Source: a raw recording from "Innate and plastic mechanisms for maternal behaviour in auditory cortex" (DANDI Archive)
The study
The authors image calcium in excitatory or inhibitory neurons of the auditory cortex of female mice while playing pure tones, recorded pup distress calls, or calls morphed to be faster or slower. They ask how much of the cortex's sensitivity to pup calls is innate, and how experience with pups and oxytocin shape it.

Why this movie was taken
It is one of many recordings in the collection, not chosen for what it shows, and may be uneventful. NV32 (C57BL/6) is a virgin female co-housed with a mother and litter, imaged at baseline, at first pup retrieval, and 24 and 48 h later; this is the 48 h session. Pup calls with changed intervals between syllables were played, but sound times are not stored. The single grey panel shows a calcium indicator (type not recorded) in excitatory neurons in vivo; a cell brightens as calcium rises with firing. The clip lasts 59.14 s (232 frames, about 3.9 per second), from raw frames 159-392 of 420. A 3-frame (0.8 s) running mean and slight smoothing blur fast events; contrast is fixed. Motion and bleaching are uncorrected. Scale is not recorded; the picture may be rotated or mirrored.

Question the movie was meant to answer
Do excitatory neurons in this field change brightness while tempo-morphed calls are played, and if so which cells, when and how strongly?

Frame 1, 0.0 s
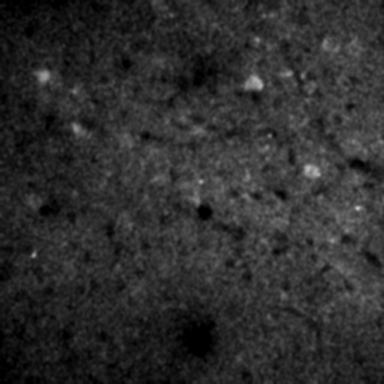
Excitatory neurons of the auditory cortex sit here within a dense felt of their own dendrites and axons, and an indicator reports the calcium that enters when they spike. The diffuse, grainy glow between cell bodies is this labelled neuropil, while the unlabelled dark discs and winding streaks are probably blood vessels cut across or running along the imaging plane; the largest, soft-edged dark patch may be a penetrating vessel or the shadow of one nearer the surface.

In other work, awake auditory cortex represents sounds sparsely (PMC2214813), and in co-housed virgins oxytocin signalling strengthens cortical responses to pup calls up to the onset of retrieval (PMC8387235). This co-housed virgin, 48 h after her first retrieval, hears calls with altered intervals, so the test is whether particular cells fire to them.

At this moment most of the population appears quiet: only about four somata stand clearly above the neuropil, and several others are faint, some ring-like around a darker nucleus, as expected of a cytosolic indicator in a resting cell. One frame cannot tell whether the bright cells are firing, or simply hold more indicator or a chronically raised calcium level; only a rise and decay would show activity.

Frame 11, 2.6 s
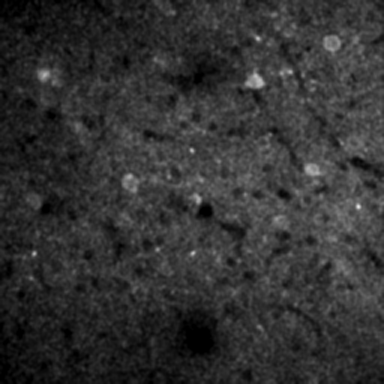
Two excitatory neurons fire in turn while their neighbours stay level, the sparse activity expected of this cortex. The ring-shaped cell near the upper-right corner, faint at the start, brightens within half a second, peaks near 1.3 s and is partly dimmed by 2.6 s. Spikes probably opened voltage-gated calcium channels, and the slower fall reflects calcium being pumped out and the indicator letting go. Its dark centre is the nucleus, which excludes the indicator. A second soma, left of centre, emerges only at 2.6 s, so the two did not fire as one volley.

One of the four initially bright cells, below the upper-left soma, fades into the neuropil by about 1.3 s, so it was probably finishing a transient. The triangular, pyramidal-looking soma and the one below it hold steady, favouring high indicator or resting calcium. Three puncta at the left flash together around 1.8–2.0 s, perhaps boutons or dendritic pieces of one neuron.

Slight focus drift cannot easily explain the ring cell's rise and fall, but without sound times neither response can be tied to a call.

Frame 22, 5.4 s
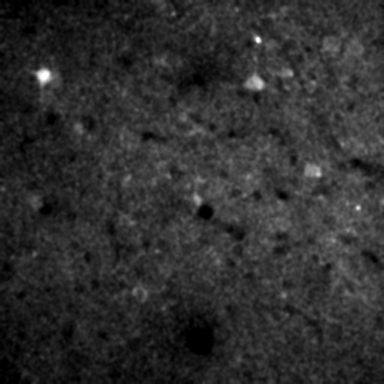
Several excitatory neurons fire within about a second of each other while calcium also rises in the labelled neuropil across the whole field. The neuropil climbs to roughly a tenth above its resting level by about 3.3 s and is nearly back by 5.4 s. In visual cortex such field-wide signals reflect pooled axonal and dendritic activity (PMC5519560), so an input or network event probably reached the whole area. The upper-left neuron responds most strongly, probably in a burst: its soma climbs from 2.6 to about 3.6 s, dips, and rises again near 4.6 s, which suggests two bouts of spiking. A thin process below it, probably a dendrite, lights up with it and fades first, as expected where a high surface-to-volume ratio speeds calcium clearance.

A smaller soma below it, probably the one that faded earlier, peaks at the same time but is nearly back to baseline by 4.9 s. A triangular soma at the left edge also brightens, more weakly, near 3.3 s, and the left-of-centre soma stays up until about 4.6 s. This overlap fits a shared input, perhaps a call, but sound times are missing. The upper-right ring cell fades, while a ring-like cell near the bottom-left corner appears around 4.4–4.9 s, another becomes clear lower in the field at 5.4 s, and a punctum above the steady pyramidal soma flares.

A slight change of focal plane could contribute to the weak rings, but not to the strong, separately timed responses.

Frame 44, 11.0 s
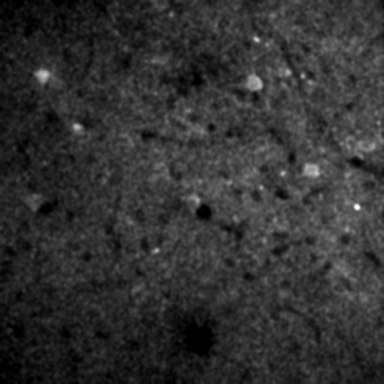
Activity passes to new cells, with a brief near-coincidence around 10 s. The upper-left neuron's calcium falls until about 9.2 s, then recovers modestly, perhaps from a few more spikes. The smaller soma below it fires again, apparently twice: it rises from about 6.7 s, peaks near 7.9 s, dips, peaks again near 9.0 s and is fading by 11.0 s. This time it peaks as its neighbour falls, and the field-wide neuropil stays low, so this firing looks more like the cell's own than the shared event near 3.3 s.

Around 10.0–10.2 s a ring-like soma or close pair near the right edge brightens sharply, while a different left-of-centre ring from the earlier one, and probably the upper-right ring cell, emerge faintly; all are much dimmer by 11.0 s. A common input, possibly a call, could recruit such separate cells, but a brief focus shift could contribute to the faint rings.

A compact punctum below the steady right-hand soma flares by 6.4 s and declines slowly without a visible parent cell, perhaps a dendrite crossing the plane. The punctum above the pyramidal soma likewise stays bright until about 10 s. The lower ring fades, while the pyramidal soma and the one below it stay nearly steady.

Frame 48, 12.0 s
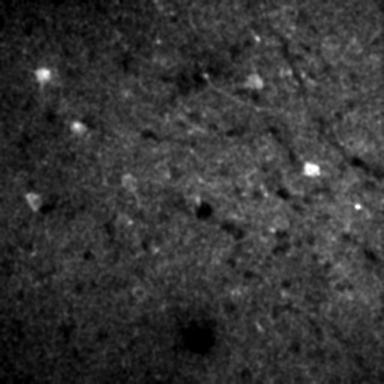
The right-hand excitatory neuron below the pyramidal soma, steady until now, fires strongly, probably in a burst of several spikes. It brightens from 11.0 s, nears the top of the display range by 11.5–11.8 s and is only slightly dimmer at 12.0 s. Its dark centre fills in, probably as cytosolic signal above and below the nucleus, and display clipping, swamp it. My earlier reading of high indicator or resting calcium may still explain its baseline, but the cell is plainly able to fire. The compact punctum below it does not rise with it, so it is probably not part of this cell's dendrite.

The burst comes as neuropil calcium rises again over the whole field, to about a tenth above rest by 12.0 s, much as it did near 3.3 s. The upper-left neuron, the smaller soma below it, the triangular soma at the left edge and the left-of-centre soma all begin to brighten too, so a broad input probably reaches them. The pyramidal soma itself changes little and only loses contrast against the brighter neuropil. A thin neurite comes into view and vessel profiles change, so a small focus shift may add to these weaker changes. Without sound times a call response cannot be claimed.

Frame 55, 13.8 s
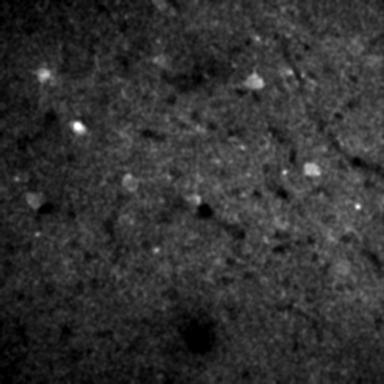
The smaller soma below the upper-left neuron fires its strongest burst so far, at the crest of the field-wide neuropil rise. Its calcium climbs from 12.0 s to the top of the display range by about 12.5–12.8 s and is still high at 13.8 s. Earlier peaks near 3.6 and 7.9–9.0 s make this cell repeatedly active at roughly 4–5 s spacing. A recurring call could drive that, but so could spontaneous firing. The neuropil itself peaks near 12.8 s, about 9.5 s after its first peak, and is half gone by 13.8 s.

Its neighbours peak at different times. The right-hand neuron falls to less than half of its peak rise by about 12.8 s and keeps a slowly fading tail, which confirms a transient above a high baseline; the upper-left neuron declines too. The triangular soma peaks weakly near 12.5 s. The left-of-centre soma peaks around 12.5–12.8 s, with faint processes, then fades.

Separate puncta flare briefly, two at lower left around 12.5–13.3 s and one beside the right-hand neuron around 13.3–13.6 s, probably boutons or dendritic pieces active at different times. The loss of the thin neurite could reflect focus drift.

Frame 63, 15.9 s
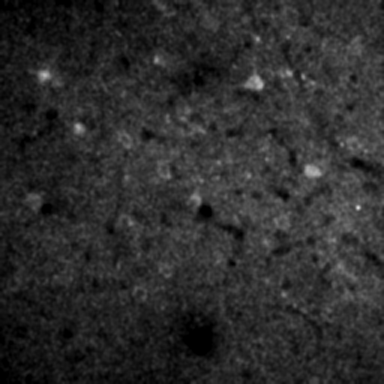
The smaller soma below the upper-left neuron stops bursting and clears its calcium. Its signal stays near the top of the display range until 14.1 s, then falls smoothly to a modest glow by 15.6–15.9 s with no visible second rise. That decay over about 2 s is probably calcium extrusion and buffering combined with slow release by the indicator, so it outlasts the spiking. The left-of-centre soma also fades, and is nearly lost by 15.1 s, while the field-wide neuropil sinks to rest by about 15.4 s.

No neuron takes over with a comparable burst. Faint ring-like somata emerge instead: one at the lower left edge, peaking near 14.8 s; two between the smaller soma and the central vessel, the nearer one clearest around 15.1–15.4 s; and others lower in the field by 15.6 s. Each rises and fades within about a second at its own time, so weak firing is likely for the clearest ones, although nearby vessel profiles also change and tissue moving through the focal plane may explain the rest.

The pyramidal neuron stays level and the upper-left and right-hand neurons only sink slightly, which argues against a volley across the visible cells. The punctum beside the right-hand neuron disappears, while the compact one below persists, so they probably belong to different processes.

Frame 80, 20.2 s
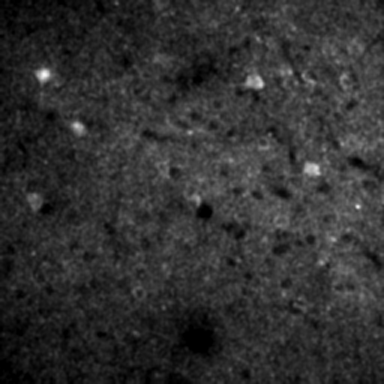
Two excitatory neurons fire nearly together and a third follows. The right-hand neuron is level until 17.4 s, reaches the top of the display range by 17.9 s, and has lost roughly two thirds of its rise by 20.2 s. That fast rise and slower decay suggest a brief burst. The upper-left neuron, which had been dimming, brightens over the same half second with the thin process below it, strengthening the view that this is its dendrite. Its soma peaks near 18.2 s and declines only gradually, still well above its starting level at 20.2 s. The smaller soma below keeps fading until about 17.7 s, peaks by 18.7 s, then declines.

Around 12 s, too, the right-hand neuron led the smaller soma by just under a second. A repeated shared input, possibly a call, could produce this order, but two occurrences may be chance. The field-wide neuropil hardly rises this time, so these cells can fire without a broad event. The roughly 6 s gap since the smaller soma's last peak weakens my 4–5 s rhythm.

The pyramidal soma holds steady, arguing against a focus shift for the bright responses; the faint upper-right rings remain uncertain.

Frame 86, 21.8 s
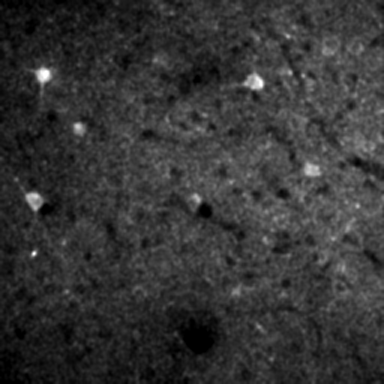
Three excitatory neurons that were level or fading brighten together at the end of this interval, the widest coincidence among the well-defined cells so far. Between 21.5 and 21.8 s the upper-left neuron, the triangular soma at the left edge and the pyramidal soma all jump, each with a thin process that is probably a dendrite, and a punctum at lower left flares. Neuropil calcium rises over the whole field at the same time, to about a tenth above rest, for the third time at roughly 9 s spacing. A shared input, possibly a recurring call, could drive all of this, though a slow network rhythm could too. Vessel profiles change, so a focus shift may add to it; the next few seconds should show whether calcium decays.

Earlier activity is more staggered. The smaller soma fires again, peaking around 20.7–21.0 s and falling as the others rise. The soma or close pair near the right edge, probably the one active around 10 s, brightens from 20.7 s, peaks near 21.0–21.2 s and is fading by 21.8 s. A separate punctum flares with it. The right-hand neuron stays nearly level, so any shared drive is selective.

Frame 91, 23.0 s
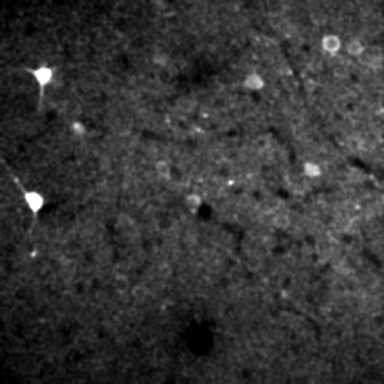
The triangular excitatory neuron at the left edge and the upper-left neuron both fire strong bursts, so their joint rise at 21.8 s was mainly real activity rather than the focus shift I allowed for. The triangular cell's calcium climbs to the top of the display range by about 22.5 s and hides its nucleus, while its upper process, probably a dendrite, lights up out to the field's edge. The upper-left soma is already near that limit by 22.0 s. Its processes strengthen until about 22.5–22.8 s, then weaken slightly, though clipping hides the somatic time course.

The pyramidal soma fires too, its first transient: it peaks about 40% above its usual level near 22.0–22.3 s, with its apical process lit, and is almost back by 23.0 s. A few spikes would suffice. The right-hand neuron and the smaller soma each add a modest rise near 22.3–22.5 s. The upper-right ring cell joins later, brightening from 22.5 s with its nucleus still dark, its fainter neighbour rising slightly with it, and several central puncta flare at different times. Neuropil calcium stays high across the field throughout. A shared input with cell-specific gain and delay could explain this broad recruitment, perhaps a call, but so could spontaneous network activity.

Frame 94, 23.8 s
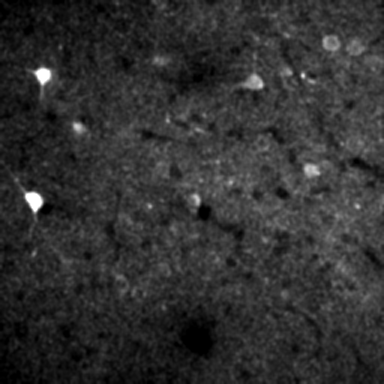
The burst in the two left-hand excitatory neurons is probably winding down. The upper-left and triangular somata stay at the top of the display range, which could hide their decline, but their dendrite-like processes shorten and dim by 23.8 s, as does the punctum below the triangular cell. Calcium should clear sooner from such thin compartments, although a focus shift may add to the fading. The field-wide neuropil signal falls by about half over the same interval, so the broad event is ending.

The upper-right ring cell holds its peak until about 23.3 s, then dims clearly. Its fainter neighbour peaks and falls in step at a lower level, favouring a brief transient in both.

The pyramidal soma is back at its usual level while its processes reappear and vessel profiles change. Focus could explain the flicker of these processes, but the brief rise of the soma near 22 s still reads as firing.

A central punctum fades as another, beside a vessel near the pyramidal soma, brightens with a short neurite, perhaps separate axonal or dendritic activity. No new soma fires strongly.

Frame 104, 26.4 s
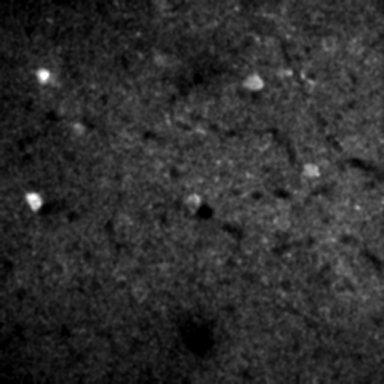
The upper-left excitatory neuron clears the calcium from the shared burst, while the triangular neuron probably fires again before it recovers; no other soma fires strongly. The upper-left soma's bright core contracts gradually from 23.8 s and its processes thin first, becoming faint by about 25.1 s and almost lost by 26.4 s. The triangular soma instead dips around 24.3 s, when darker internal structure shows briefly, then returns fully to the display limit by about 25.1 s and falls only after 25.6 s, enough by 26.4 s for its nucleus to show again. Because the neighbouring upper-left cell keeps fading through that rebound, renewed spiking explains it better than a focus change, though one cannot be excluded. That would also explain why its calcium stays high for several seconds after the onset near 21.5 s.

The smaller soma also fades steadily without another peak, and the upper-right ring cell sinks nearly into the neuropil, as expected after a transient. The pyramidal and right-hand neurons change little. The pyramidal cell's side process reappears around 25.6–25.9 s and is lost again by 26.4 s while vessel profiles shift, so focus drift probably explains it and may sharpen the last drop on the left.

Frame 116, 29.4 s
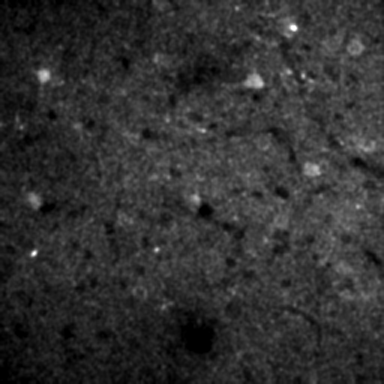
The two left-hand excitatory neurons finish clearing their shared calcium load, while small compartments become active. The triangular cell fades gradually to a modest glow; the upper-left cell falls until about 28.4–28.9 s, then levels off. With less clipping, both declines are clearly gradual, supporting recovery by calcium extrusion and slow indicator release over a purely focal loss. The smaller soma sinks almost into the neuropil without firing again.

A punctum below the triangular cell flares at 27.4 s, is nearly gone by 28.7 s and is bright again at 29.4 s. Because that soma keeps dimming, the punctum probably belongs to another neuron's axon or dendrite, or to a dendritic branch active on its own. The field moves slightly as it vanishes, so focus may deepen that dip. Near the upper right, a compact spot appears by 28.4 s and stays bright within a faint halo, perhaps a dendrite crossing the plane or part of a partly focused soma.

At 29.4 s the fainter neighbour of the upper-right ring cell starts to brighten while the ring cell itself does not change, which points to the start of a transient rather than a focus shift. The field-wide neuropil signal begins to lift as well. The pyramidal and right-hand somata remain nearly level.

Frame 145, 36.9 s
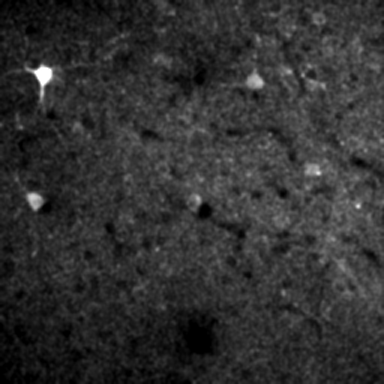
Several scattered compartments become active together around 30 s, and firing then returns cell by cell to a strong burst in the upper-left neuron. At 30.0–30.5 s the neighbour of the upper-right ring cell flares to the display limit, a faint ring nearer the upper-left neuron appears, the ring cell and the right-edge cell rise weakly, and puncta flash at the left edge and far lower field, while neuropil calcium rises about 8% everywhere. Such spread suggests a broad input or network event that spares the main somata. A left-of-centre soma, probably the one active near 2.8 and 12.8 s, peaks at 33.3 s and fades by 35.6 s.

The triangular neuron fires from about 35.0 s, its upper process returning, then steps up again near 36.4–36.9 s. The upper-left neuron begins to rise near 36.0 s and reaches the display limit by 36.6 s, its nearby processes lit, probably as back-propagating spikes carry calcium entry into dendrites. So the triangular cell leads by about a second, and its second step coincides with its partner's burst. A thin strand toward the midfield brightens from 34.8 s, before the upper-left soma, so it probably belongs to another neuron.

The pyramidal soma stays level. The punctum below the triangular cell vanishes by 32.5 s, returns near 34.0 s and fades again by 36.9 s; its gradual declines resemble calcium transients, though focus may contribute.

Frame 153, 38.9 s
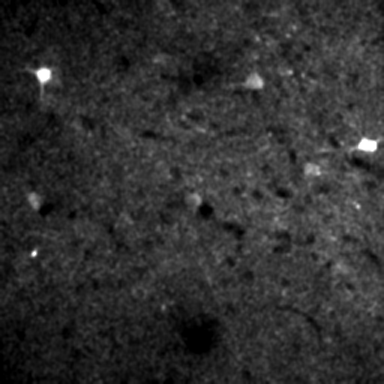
A previously inconspicuous excitatory neuron near the right edge fires a strong burst. Its soma is lost in the neuropil until 37.9 s, glows faintly at 38.1 s and reaches the display limit by 38.7 s, with its dark nucleus just visible before it is swamped at 38.9 s. A thin process toward the midfield, probably a dendrite, lights up with it. This may be the cell or close pair active near 10 and 21 s, now far more strongly. The nearby pyramidal and right-hand somata stay nearly level, so focus drift cannot explain it; the trigger, call or spontaneous input, is unknown.

The upper-left neuron is clearing its load: its processes shrink while its soma stays clipped. The triangular neuron fades steadily. The punctum below it brightens from 37.1 s and stays near the display limit from 37.6 s, out of step with that soma; this shifts me back toward real activity in another neuron's process, over the focal flicker I suggested.

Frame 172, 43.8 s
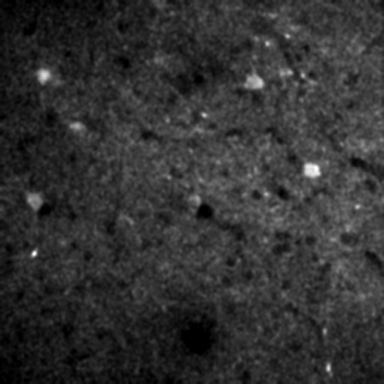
The burst near the right edge ends as the right-hand excitatory neuron below the pyramidal soma begins its own. The right-edge neuron stays at the display limit until about 40.5 s, then loses most of its signal by 42.2 s and is nearly back in the neuropil by 43.8 s. As clipping lifts, it shows two lobes, keeping open my idea of a close pair, though one cell with a dark nucleus could look similar.

The right-hand neuron is level until 41.7 s, peaks near 42.5 s, falls by almost half by 43.5 s and is climbing again at 43.8 s. Its response outlasts its earlier transients because the cell probably fires a second time. The smaller soma below the upper-left neuron starts to rise near 43.3 s and is clear by 43.8 s, a third case of following this cell, here by more than a second. Shared input is possible, but the smaller soma has also fired without it.

The upper-left neuron clears its calcium gradually, its processes first. The triangular soma and the punctum below it both dim, then recover; focus may contribute. The compact upper-right spot seen near 29 s flares again, peaking near 40.7 s. Two aligned puncta at lower right probably belong to one neurite.

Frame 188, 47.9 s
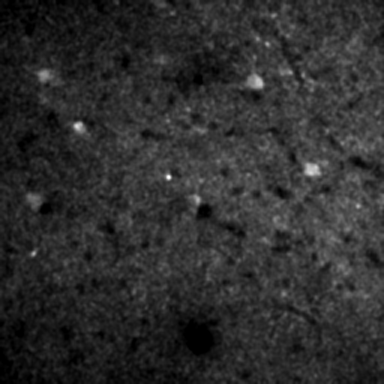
Three excitatory neurons peak together near 44.5 s, and calcium rises in the neuropil of the whole field with them. The smaller soma below the upper-left neuron jumps from a modest glow at 43.8 s to the display limit by 44.5 s, stays there until about 46.6 s, and is much dimmer by 47.9 s. The right-hand neuron's second burst also reaches the display limit by 44.3 s, higher than its first, and declines from about 45.6 s. The triangular neuron brightens with them to 44.8 s, its nucleus still dark, then fades well below its starting level, so its rise was a moderate transient. Neuropil calcium climbs to about a tenth above rest at 44.5 s and is back to rest by 47 s.

This near-coincidence complicates my simple leader-follower reading: a broad input around 44 s may have reached all three. It was selective, since the upper-left neuron keeps clearing calcium and the pyramidal soma stays nearly level. The triangular cell can therefore fire without its usual upper-left partner.

A compact punctum near midfield flares from 46.3 s, peaks near 47.1 s and persists with no soma rising alongside it, probably a bouton or dendritic piece of another neuron. The punctum below the triangular cell fades from about 46 s.

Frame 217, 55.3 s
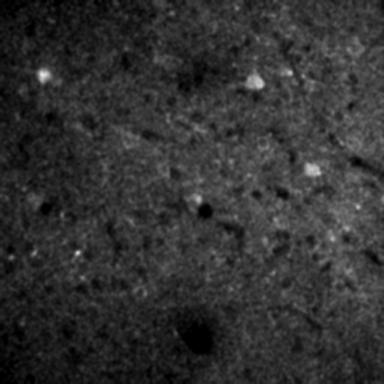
Excitatory neurons fire in sequence across the field, and the most striking newcomer is a ring-like cell in the lower left half of the field. It rises out of the neuropil from 48.1 s, peaks near 48.6–48.9 s at more than three times its resting signal and fades by about 50.5 s. Nothing near it changes as much, so this is firing rather than focus.

The upper-left neuron then bursts: it is dim at 50.4 s, near the display limit by 51.2 s with the dendrite-like process below it lit, and declines gradually to 55.3 s, the process fading first. Its last large bursts began near 21.5 and 36 s, so the roughly 15 s spacing hints at a recurring input, but three bursts without sound times are weak evidence. The neuropil does not rise with this burst, and the triangular cell stays level.

The right-edge soma brightens from 52.2 s, peaks at 52.7 s and fades over two seconds. A soma between the smaller soma and the central vessel peaks near 53.8 s, with a tapered body and a process pointing up and left, suggesting a pyramidal neuron with its dendrite; it is not the left-of-centre cell of 33 s, but probably the ring seen faintly near 15 s. Puncta at lower left flare by 55.0 s.

The smaller soma clears its calcium, and the midfield punctum flickers once more near 50.3 s before fading. The pyramidal and right-hand somata remain nearly level, so recruitment is again selective and staggered.

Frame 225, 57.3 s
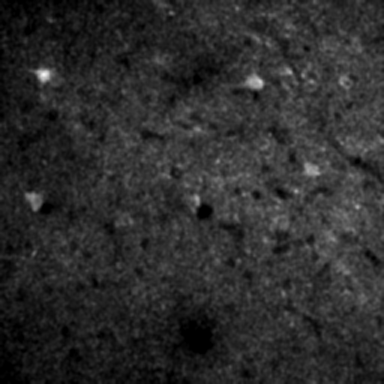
The upper-left and triangular excitatory neurons, the pair that rose together near 21.5 s and about a second apart near 36 s, become active together again. Both brighten by 56.1 s and peak around 56.3–56.6 s. The upper-left cell adds calcium on top of an unfinished decay, and its lower process lights up at 56.6 s, probably as spikes invade the dendrite, then fades by 57.3 s. The triangular cell's nucleus stays visibly darker and its soma dims only modestly, so this response is weaker than its strongest burst. Neuropil calcium also rises across the field, by about 7% near 55.8 s, and falls back by 57.3 s. Repeated pairing strengthens the case for shared input, although the triangular cell stayed level during the upper-left burst near 51 s. This renewed rise only about 5 s later weakens my 15 s spacing.

A punctum beside the right-hand neuron flares at 56.6–56.8 s and quickly fades, perhaps another cell's bouton or dendrite. Lower-left puncta peak one after another between 55.0 and 55.8 s and decay over about a second, more like separate brief activity than a focus change. Small upper-right rings below the usual ring-cell pair show weakly by 57.3 s, and focus may contribute there. The pyramidal soma only loses contrast briefly, and the smaller soma stays silent.

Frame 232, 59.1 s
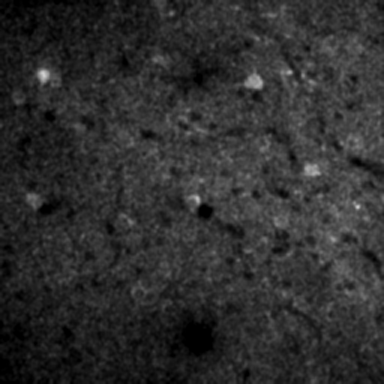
The upper-left and triangular excitatory neurons clear the calcium from their last joint response, and no soma starts a new burst before the clip ends. The triangular cell fades to a modest, rounder glow, mostly by 58.4 s; the upper-left cell dims more slowly, losing its fine processes but keeping a bright core, consistent with a larger load. The small ring that showed weakly at 57.3 s, below the usual upper-right ring pair, is mostly gone by about 57.9 s. Because vessel profiles shift and faint dark-centred rings emerge elsewhere, including one beside the upper-left neuron and a crescent against the central vessel, a focus shift probably explains these and some of the left-hand fading. A punctum below the right-hand neuron brightens modestly from 58.4 s, while that soma and the pyramidal one stay level.

Overall, about a dozen excitatory neurons fired, some repeatedly and strongly, while most of the field stayed quiet; several responses clustered with field-wide rises in neuropil calcium. Shared input is therefore likely at those moments, but without sound times the movie cannot separate call responses from spontaneous network activity or reveal any effect of pup experience.

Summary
Excitatory neurons in the auditory cortex fire sparsely. Spikes let calcium into soma and dendrites, the indicator brightens within about a second, and the signal decays over seconds as calcium is cleared. Over 59 s about a dozen cells produced clear transients, some strong and repeated, while most of the field stayed near neuropil level. Isolated spikes could easily be missed: in other work fewer than 10% of single spikes were often detected under population imaging (PMC8060029).

The upper-left neuron was the most conspicuous, with bursts near 3.6, 18, 22, 36.9, 51.2 and 56.6 s. The smaller soma below it peaked near 3.6, 7.9, 9.0, 12.8, 18.7, 20.7 and 44.5–46.6 s. The right-hand neuron fired near 11.8, 18, 42.5 and 44.3 s. The triangular cell at the left edge fired strongly from 21.8 s, probably again near 25 s, and less strongly near 35–37, 44.8 and 56.6 s. The right-edge cell burst at 38.7–40.5 s, with smaller responses near 10, 21 and 52.7 s. Other cells fired once to three times: two neighbouring upper-right ring cells (1.3 and 23 s; 30.5 s), the left-of-centre soma (2.8, 12.8 and 33.3 s), a lower ring cell (48.7 s) and a tapered soma (53.8 s). The pyramidal soma fired once, near 22 s. Dendrite-like processes lit with the larger bursts and usually faded before their somata.

Neuropil calcium also rose across the whole field, by about 7–13%, near 3.3, 12.8, 22.3, 30.2, 44.5 and 55.8 s, often together with several somata.

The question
The movie answers this partly. Excitatory neurons clearly change brightness, at the times above. The frames show the smaller soma at 13.8 s, the upper-left and triangular neurons at 23.8 s and the right-edge neuron at 38.9 s, each much dimmer or inconspicuous at 0.0 or 59.1 s. The pyramidal soma, nearly level in all five, argues against drift as the cause.

Strength is approximate, because several peaks reach the display limit. Peak rises over resting signal were at least 2.8-fold for the smaller and triangular cells, 2.2 for the right-edge cell, 1.4 for the upper-left and 0.9 for the right-hand neuron, and about 0.4 for the pyramidal soma. The lower ring cell, not clipped, rose about 2.4-fold.

Whether calls drove any burst is unanswered. Sound times are missing, and similar field-wide neuropil rises appear in three other recordings, two from this mouse and one from another, without a common spacing and without a silent control. One session also cannot show effects of pup experience or oxytocin.

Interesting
1. Onsets in thirteen chosen somata clustered in time more than when their traces were shifted at random (about 1 in 5,000), and several clusters fell on the neuropil rises, whose peaks were roughly 7–14 s apart. Neuropil pools many axons and dendrites and follows stimuli more reliably than single cells in visual cortex (PMC5519560), so this may be the best place to look for call responses. Confidence is high that the events exist, low on whether calls or brain state cause them. Recorded sound times, silent trials and pupil or movement tracking would separate these.

2. The upper-left and triangular neurons rose together near 22 and 56 s, with an offset near 36 s, but each also fired alone. The smaller soma followed the right-hand neuron by roughly 0.7–1 s near 12 and 18 s and more than a second after 42 s. None of about 200 time shifts matched either relation. They may share inputs with different gains and delays. Confidence is moderate in the timing, low in any direct connection. The full session and targeted photostimulation of either cell would test this.

3. The pyramidal soma stayed bright yet fired only once, weakly, during the broadest event, whereas the right-hand neuron, also bright at baseline, fired repeatedly. It may be poorly driven by these calls, or dulled by excess indicator. Confidence is high in the single transient, low on the cause. A calcium-insensitive marker and pure tones could separate these.

4. The punctum below the triangular cell flared repeatedly, sometimes with that soma and sometimes, as at 38.9 s, while it dimmed. It may be another neuron's bouton or a dendritic branch active on its own. Confidence is moderate at best, since focus affects it. Motion-corrected volumetric imaging and sparse labelling would test it.

